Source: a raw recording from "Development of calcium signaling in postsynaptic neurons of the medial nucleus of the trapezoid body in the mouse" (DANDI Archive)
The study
The MNTB is an auditory brainstem relay of glycinergic neurons, each driven by a giant glutamatergic synapse, the calyx of Held. The authors image calcium in brainstem slices from mice aged one day to three weeks, spanning hearing onset (about day 12), while giving transmitter receptor agonists or trains of electrical stimuli.

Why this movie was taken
It is one of many recordings made to compare calcium signalling across ages. Female mouse, postnatal day 21; electrical stimulation at 10 Hz (uncertain: the file was named 1 Hz when acquired). Widefield GCaMP fluorescence, brighter when calcium rises. Left: fluorescence at fixed contrast, not corrected for bleaching. Right: dF/F against each pixel's running 40 s median after removal of a linear trend (black -2.5%, dark grey no change, white +7.5%); sustained changes are therefore suppressed. There, paired light and dark edges suggest tissue movement, and horizontal bands or uniform shifts may be optical. Motion is not corrected. The clip runs 0 to 192 s in 97 frames, about 2 s apart (every second raw frame; the start and end of the recording are left out). Pixels are binned 4x4. Stimulation times and spatial scale are not recorded; the picture may be rotated or mirrored. Nobody chose this recording for what it shows; it may be uneventful.

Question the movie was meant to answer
Does calcium in MNTB neurons change during electrical stimulation at this age, and if so, in which cells and when?

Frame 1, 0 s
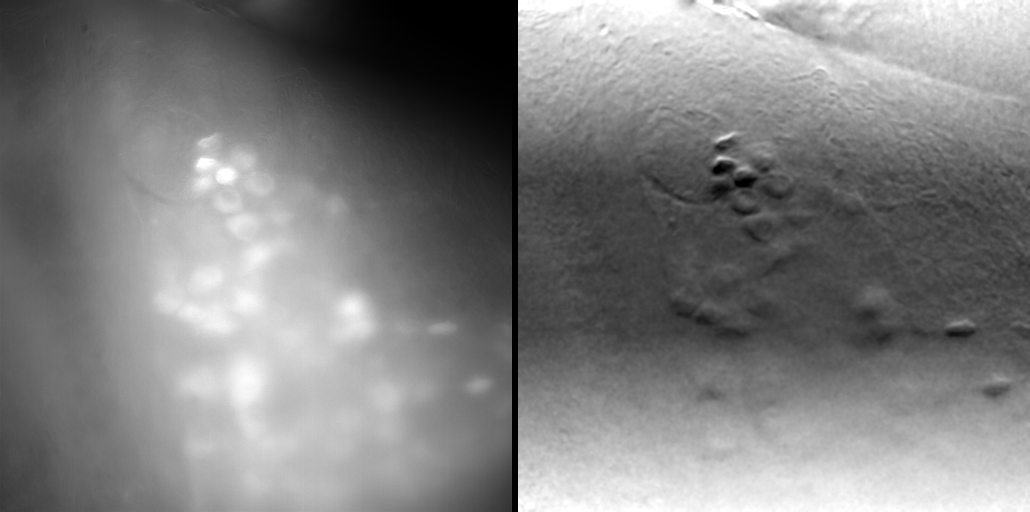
The principal neurons of the MNTB are sign-inverting relays. A globular bushy cell in the opposite cochlear nucleus excites each one through a single calyx of Held, and the neuron answers with precisely timed glycinergic inhibition of other auditory brainstem nuclei. Postsynaptic calcium can enter through voltage-gated channels during spikes and through some glutamate receptors, or leave internal stores, before buffers, pumps and exchangers remove it. By P21, well after hearing onset, other work shows fast AMPA currents, reduced NMDA currents and strong potassium conductances that keep spikes brief, so each spike probably admits little calcium. Stimulation at 10 Hz, if that label is right, is modest for a synapse that can follow hundreds of hertz, and the test is whether it raises somatic calcium at all.

GCaMP marks a loose cluster of rounded somata, probably MNTB neurons. Several are rings with dim centres, as expected when the sensor is kept out of the nucleus. A few fill brightly, which could reflect high expression, high resting calcium or poor health; brightness alone cannot decide. No cell shows a convincing calcium rise now: the paired light and dark edges on somata fit tissue shift, and the broad bands crossing cells and background alike are probably optical.

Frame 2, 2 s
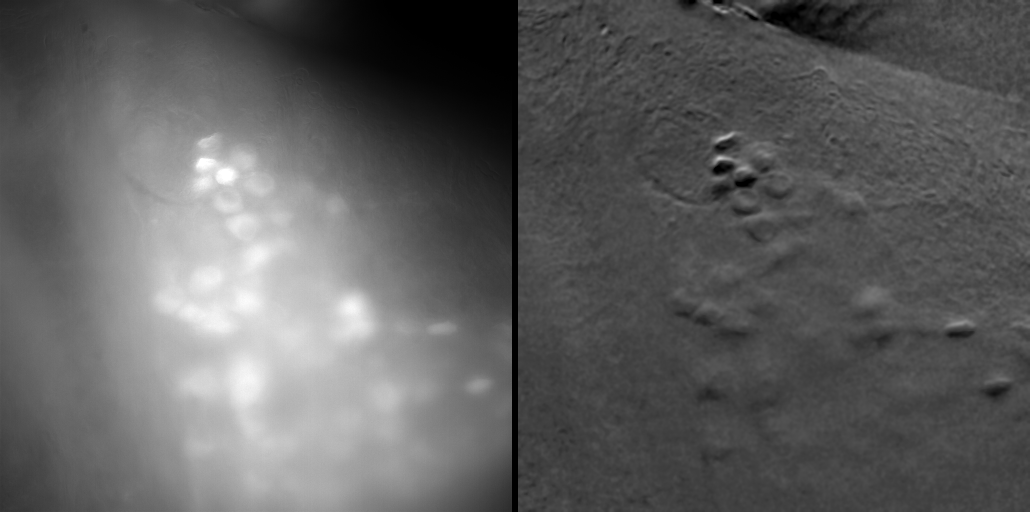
The MNTB neurons show no visible calcium response over these two seconds. The broad brightening that crossed somata, neuropil and the area beyond the slice edge has gone, while the fluorescence of individual cells looks the same. Calcium bound to GCaMP in separate neurons would not fall together with cell-free background in one smooth band, so this supports the earlier optical reading.

The light and dark edges on the somata remain, with the same orientation from the upper cluster to the outlying cells. A rise in cytosolic calcium should brighten the whole cytoplasm, or the ring around the nucleus, rather than one side against the other. The slice is therefore probably sitting slightly away from its typical position over the following seconds, as in slow drift. With stimulus timing unknown, this quiet could mean that no train is being delivered, or that the neurons' calcium entry is too small to see against the movement.

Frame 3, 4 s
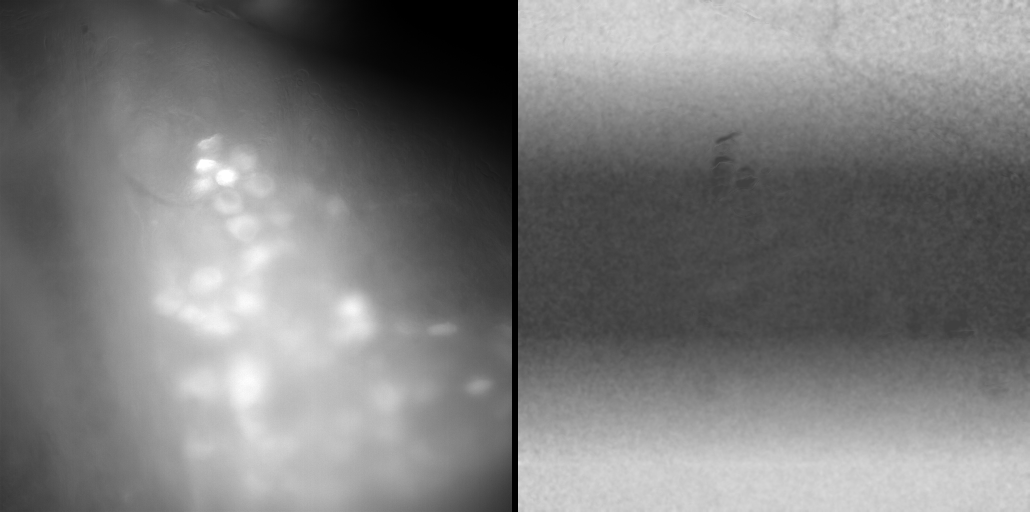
The MNTB neurons still give no detectable calcium response: no soma brightens relative to the tissue around it, either in the upper cluster or among the outlying cells. The brightening that has returned crosses neurons, neuropil and the cell-free area beyond the slice edge by a similar proportion, leaving a middle strip near baseline. That fits a change in illumination or exposure; calcium entry driven by calyces should instead pick out individual cell bodies.

The paired edges on the somata have almost vanished, leaving only thin dark traces on a few upper neurons. The slice has therefore jumped back to near its reference position within about two seconds, a brief shift or jitter that could ride on a slower creep. With the displacement largely gone, the neurons can be read more cleanly, and they look quiet. A small calcium rise could still be hidden, and whether the calyces are being driven remains unknown.

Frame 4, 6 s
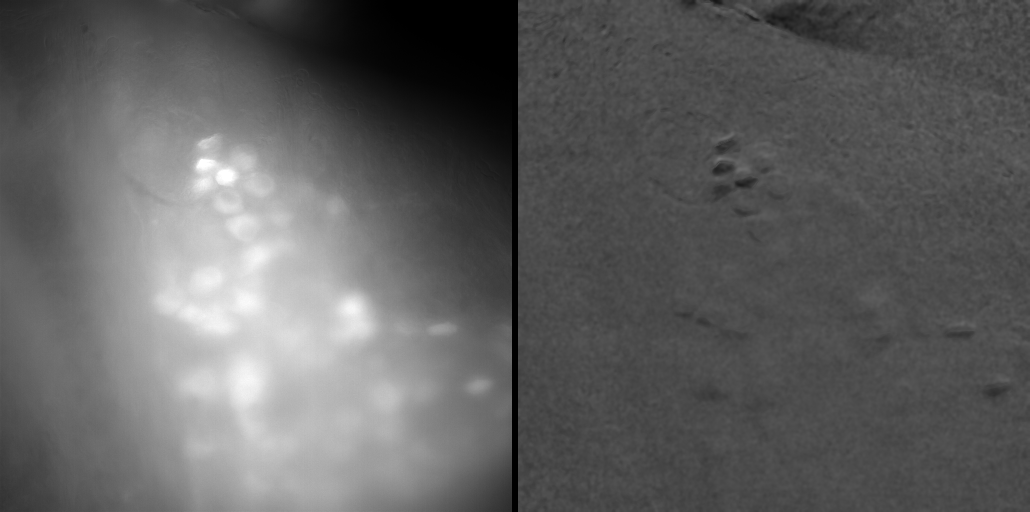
The MNTB neurons still show no calcium rise that can be separated from movement. Dark crescents have returned along the same side of many somata, from the upper cluster to the outlying cells, some with a thin light rim opposite. A faint brightening over one large outlying neuron is also paired with a dark edge, so it is not good evidence of calcium entry. Falling calcium should dim the whole cytoplasm, and it would not also mark the slice margin and a thin line beside the cluster, as happens here. The tissue has probably shifted again as a piece, which fits the brief, repeated jitter inferred at 4 s.

The broad brightening has disappeared from neurons and cell-free background together, further weakening any link to synaptic drive. With the neuropil near baseline, a large, synchronous population response is unlikely at this moment. Small spike-driven calcium signals could still go undetected, and the calyces may not be stimulated yet.

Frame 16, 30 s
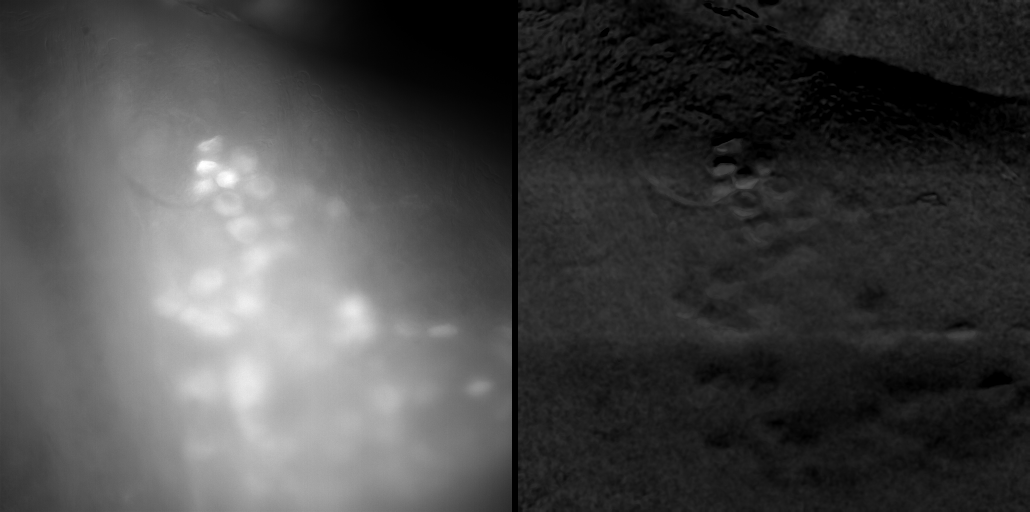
The MNTB neurons still show no calcium rise attributable to synaptic drive; the clearest event is a displacement of the slice. Between 6 and 14 s the paired edges keep one orientation, apart from blinking out at 8 s. They nearly vanish at 18 s, then return reversed at 22 s and strengthen by 26 s, in upper and outlying neurons alike. The tissue has therefore passed through its usual position and sits on the other side, so slower movement accompanies the jitter.

The large outlying neuron goes from slightly bright to clearly dark, and several deeper, blurred somata dim by 30 s. Falling calcium could do this, but a shift in position or focus is likelier because it coincides with the reversal. The strong brightening at 22 s spans cell-free background as well as tissue, so it is probably optical. Any small spike-driven calcium entry would be hard to recover here, and stimulation remains unconfirmed.

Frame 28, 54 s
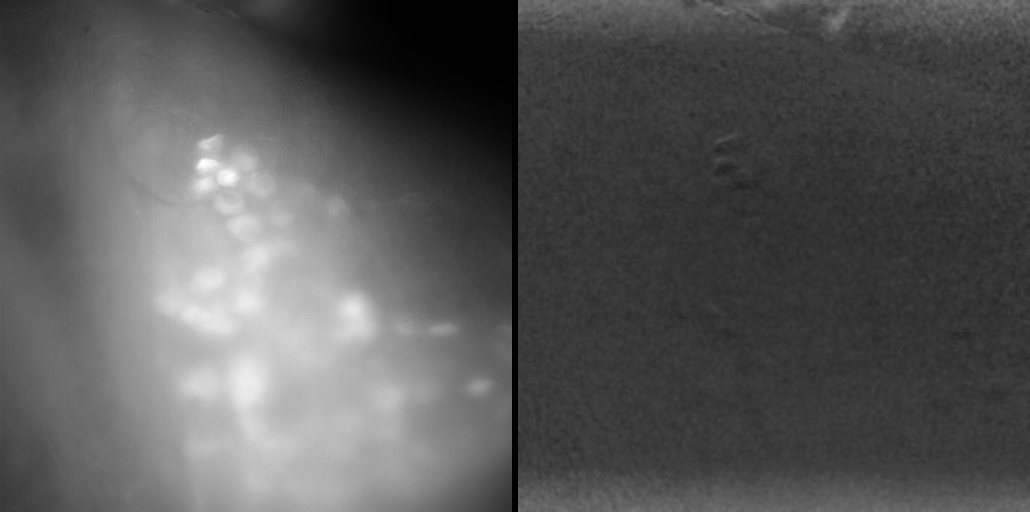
The MNTB neurons still show no sustained calcium rise; the slice instead slides back and overshoots. The displacement seen at 30 s peaks at 34 s, weakens at 38 s and is crossed by 42 s. The paired edges then return reversed at 44 to 46 s and are clearest at 48 s, a swing of roughly an eighth of a soma's width. The large outlying neuron's dimming fades together with the edges on the upper somata, supporting movement or refocusing over falling calcium. From 50 to 54 s the slice jitters, and only weak edges remain on the upper neurons.

A deeper soma looks faintly brighter at 40 to 44 s, as does a smaller outlying cell, and both fade from 46 s. The same cells were dim at 28 to 34 s, and their signal falls and rises with the slice's position, so this is a weak candidate for calcium entry. The severe darkening at 34 s spans cell-free background and is probably optical.

No soma brightens as a whole at 50 to 54 s, so a large synchronous response is unlikely then. The calyces may be unstimulated, or each spike may admit too little calcium to detect.

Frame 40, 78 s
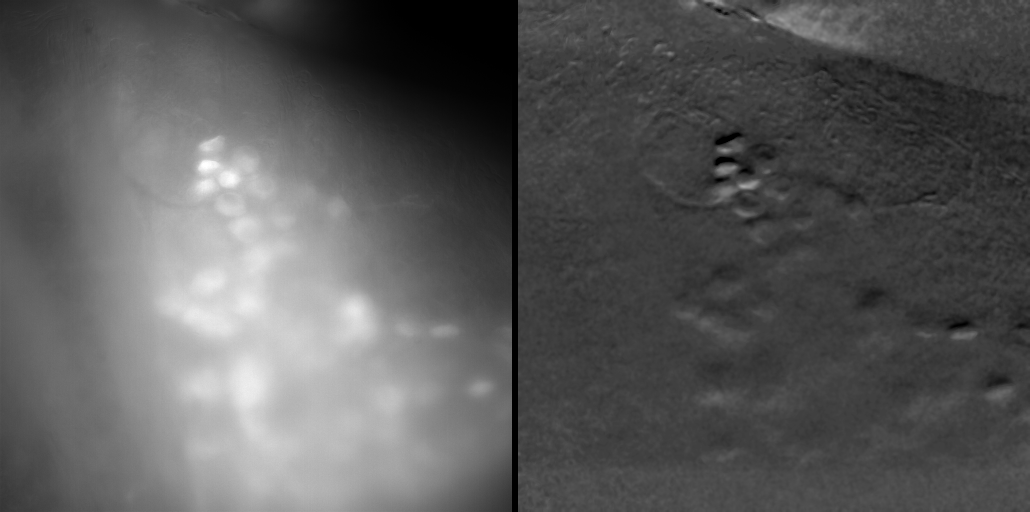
The MNTB neurons still show no calcium rise separable from movement, although 62 to 66 s gives the best candidate so far. The large outlying neuron, a few deeper somata and the neuropil toward the slice margin brighten together, then fade by 70 to 74 s. Synaptic drive could do this through spike-driven calcium entry, but the upper somata carry paired edges at the same time, and by 78 s the pattern has largely inverted: those edges reverse, while the large neuron and marginal tissue go dark.

Between 74 and 78 s the neurons and slice margin also shift visibly together in the fluorescence itself. A rigid slide probably explains both phases, because tissue that dims toward its margin would brighten when displaced one way and darken the other. When the large neuron is followed through the slide, its brightness above the surrounding tissue departs from baseline by only about 0.2% of its light, so little is left for calcium to explain. The steep darkening at 58 s again includes cell-free background, so it is probably optical. At 74 s no somata stand out, but the slice is crossing its usual position in mid-slide and the moving baseline could hide a lasting response.

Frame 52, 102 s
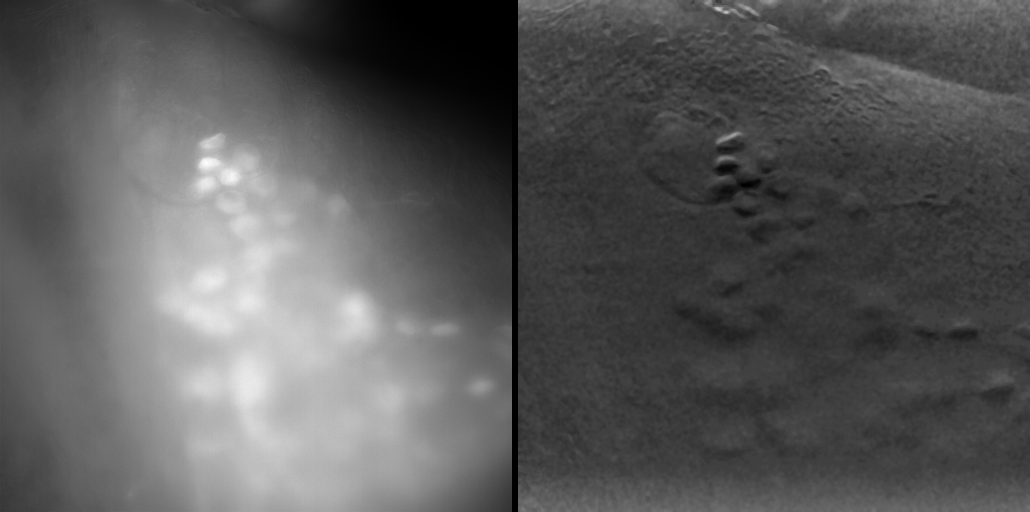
The MNTB neurons still show no calcium rise that could be assigned to calyx drive; the slice slides back through its usual position instead. From 78 to 86 s the paired edges on upper and outlying somata weaken, and by 90 s only the upper cluster and traces on the outlying cells keep them. By 102 s the edges have reversed, the neurons sit slightly closer to the slice margin, and the marginal tissue brightens, as a rigid slide predicts. The large outlying neuron's dark patch fades, then returns on its opposite side, which supports displacement over falling calcium.

This is the stretch in which a response might be expected. In two recordings from younger mice with the same frame schedule, driven at 100 Hz, some somata and the neuropil brighten from about 92 to 94 s and peak near 94 to 96 s. If the timing here was the same, these P21 neurons do the opposite: several upper and deeper somata look slightly dim at 94 to 98 s, and the neuropil around them stays within about half a percent of baseline. A small calcium fall is possible, but the dimming grows with the reversed edges, so movement plus slight defocus is likelier. The severe banding at 82 and 98 s includes cell-free background and is probably optical.

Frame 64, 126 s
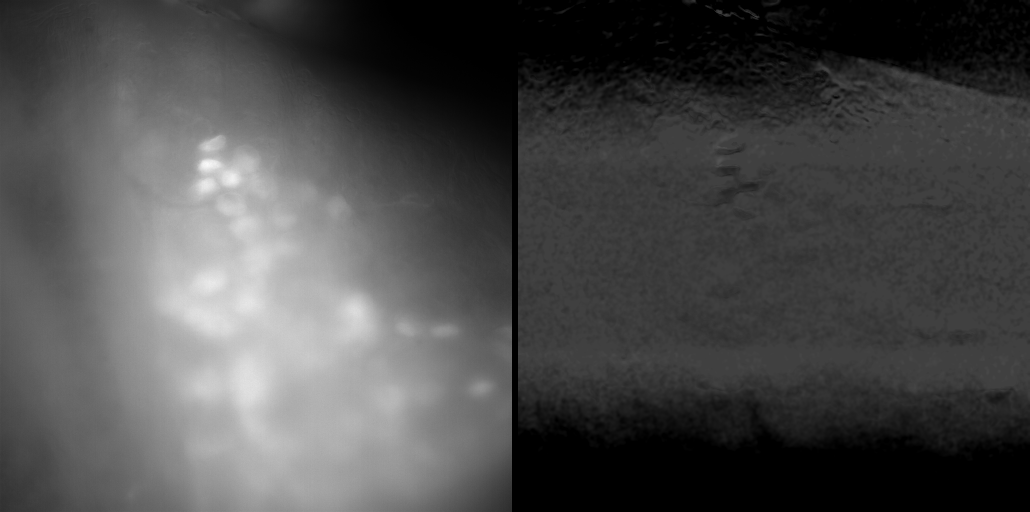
The MNTB neurons still show no calcium rise that points to calyx drive; the slice instead relaxes from the displaced position it held at 102 s. The paired edges persist on upper and outlying somata at 106 s, weaken together through 110 and 114 s, and are almost gone by 118 to 122 s. The large outlying neuron's light and dark flanks fade on the same schedule, as a rigid slide predicts. At 126 s only faint edges remain, mainly on the upper cluster, and the neurons sit slightly farther from the slice margin than at 102 s.

No soma brightens as a whole at 118 to 122 s, which argues against a large, brief, synchronous response; several deep somata dim at 120 s, when the slice has moved farthest from its margin. This says less about a slow response: the mid-slice tissue is so uniform, almost without noise, that the running median is probably tracking the current values. The large swings at 110 to 126 s include cell-free background and are probably optical.

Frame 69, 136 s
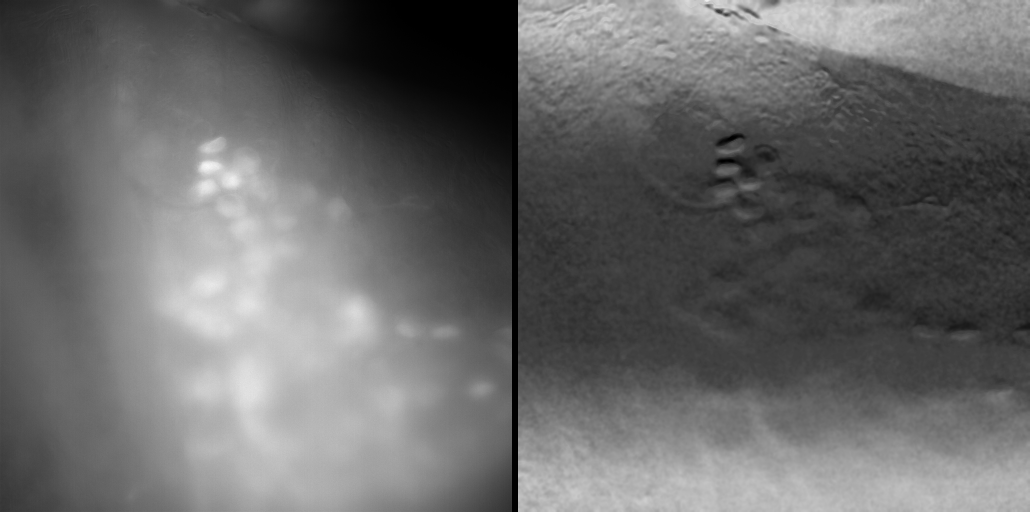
The MNTB neurons show no calcium rise attributable to calyx drive; the slice slides steadily away from its margin throughout these ten seconds. From 128 to 132 s the somata nearly vanish into the surrounding tissue, and none brightens as a whole. That blankness does not mean rest. The tissue is already travelling at a steady pace, and in mid-slide the running median matches the current frame, so movement and any slow calcium change cancel out together. Only a large, brief, synchronous transient is made unlikely here.

By 134 s paired edges return on the upper somata, reversed from the faint ones at 126 s, and by 136 s they strengthen and extend to the smaller outlying cells. The dark side faces the slice margin and the light side faces away, which fits tissue carried away from that margin. Marginal tissue darkens relative to the cell-free area, as this slide predicts. Dark patches on the large outlying neuron and some deeper somata appear on the same schedule, making movement likelier than calcium loss. The abrupt brightening at 136 s includes cell-free background, so it is probably optical.

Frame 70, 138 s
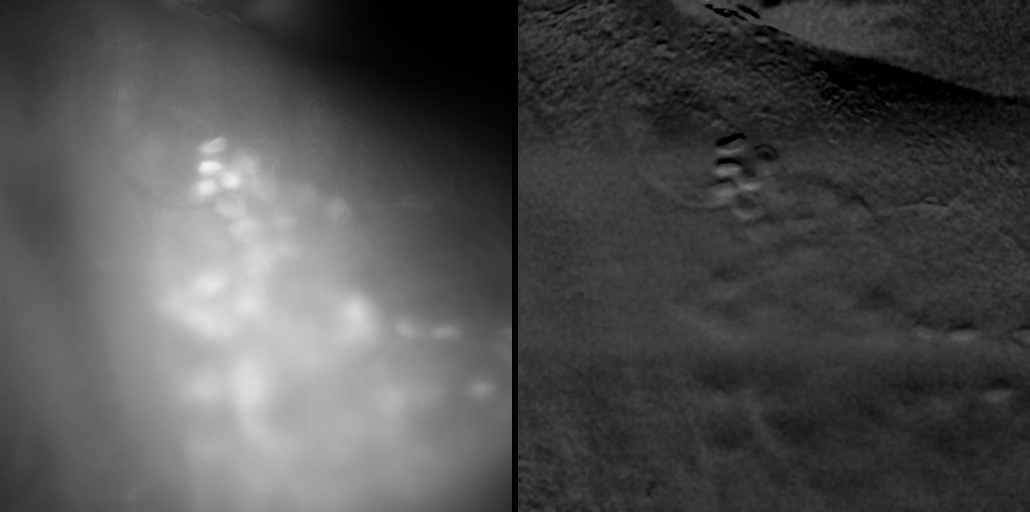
The MNTB neurons still show no calcium rise attributable to calyx drive, and the slice largely holds the displaced position it reached at 136 s. The upper somata and smaller outlying cells keep their paired edges in the same orientation, with the dark side toward the slice margin. The marginal tissue also stays darker than the cell-free area. This persistence supports a sustained slide rather than a momentary jolt.

The broad brightening has collapsed in tissue and cell-free background alike within two seconds, so it again looks optical and not like synaptic calcium entry. With it gone, faint dim patches appear over several blurred, deeper somata farthest from the margin, and the large outlying neuron remains slightly dark. Calcium loss is possible, but slight displacement or defocus is likelier while the other cells are still shifted. No soma brightens as a whole, although a small spike-driven signal could be hidden.

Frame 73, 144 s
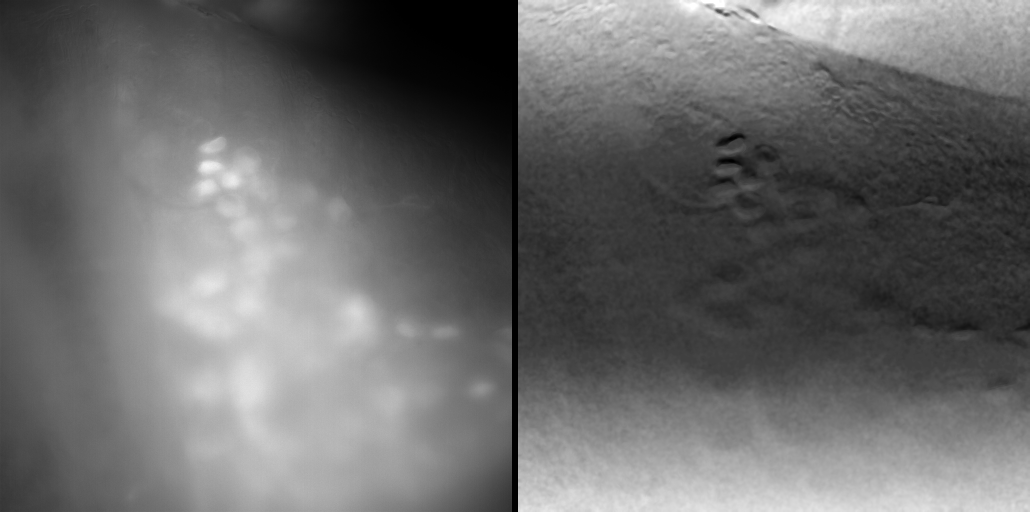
The MNTB neurons show no calcium build-up over these six seconds. If calyces were firing them at 10 Hz, each soma would receive about 60 inputs, and GCaMP's slow decay should let repeated small calcium entries sum into a whole-cell rise. No soma in the upper cluster, and no outlying cell, brightens progressively. Either stimulation is absent or spikes bring in too little calcium to detect; these frames cannot separate the two.

The paired edges on the upper somata and smaller outlying cells keep their orientation throughout, and the large outlying neuron stays slightly dark, so the slice is still holding the position it reached at 136 s.

From 142 s the deep tissue farthest from the margin brightens smoothly across somata and neuropil, without outlining cells. Cell-free background beyond the opposite edge brightens too, making an optical change likelier than calcium entry. The dim patches over the deepest somata become harder to see beneath it, so their partial loss is not evidence of calcium recovery.

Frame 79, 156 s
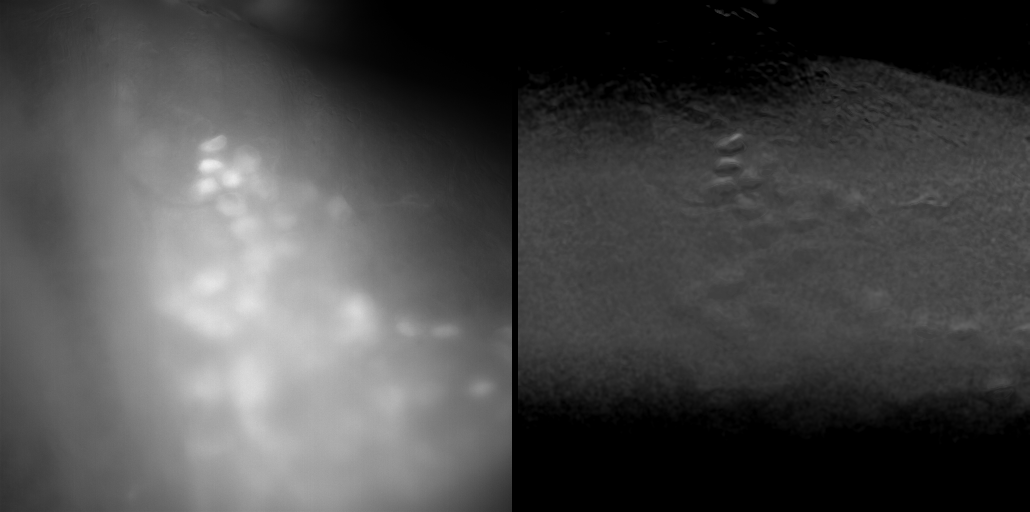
The MNTB neurons still show no calcium rise attributable to calyx drive; the slice leaves the position it had held since 136 s and slides back toward its margin. Paired edges on the upper somata persist to 150 s, nearly vanish at 152 s, then reverse faintly at 154 s and more clearly by 156 s. The smaller outlying cells turn from dark to light on nearly the same schedule, and the large outlying neuron goes from dark at 150 s to slightly bright at 156 s. Calcium entry could brighten that neuron, but the shared timing favours movement, and several deeper somata look faintly dim instead, which argues against a synchronous response.

At 152 s the middle tissue is smooth and featureless, so the running median is probably tracking current values there, and that blank moment is weak evidence of quiet neurons. The abrupt darkening at 156 s takes in deep tissue and cell-free background alike, so it is probably optical.

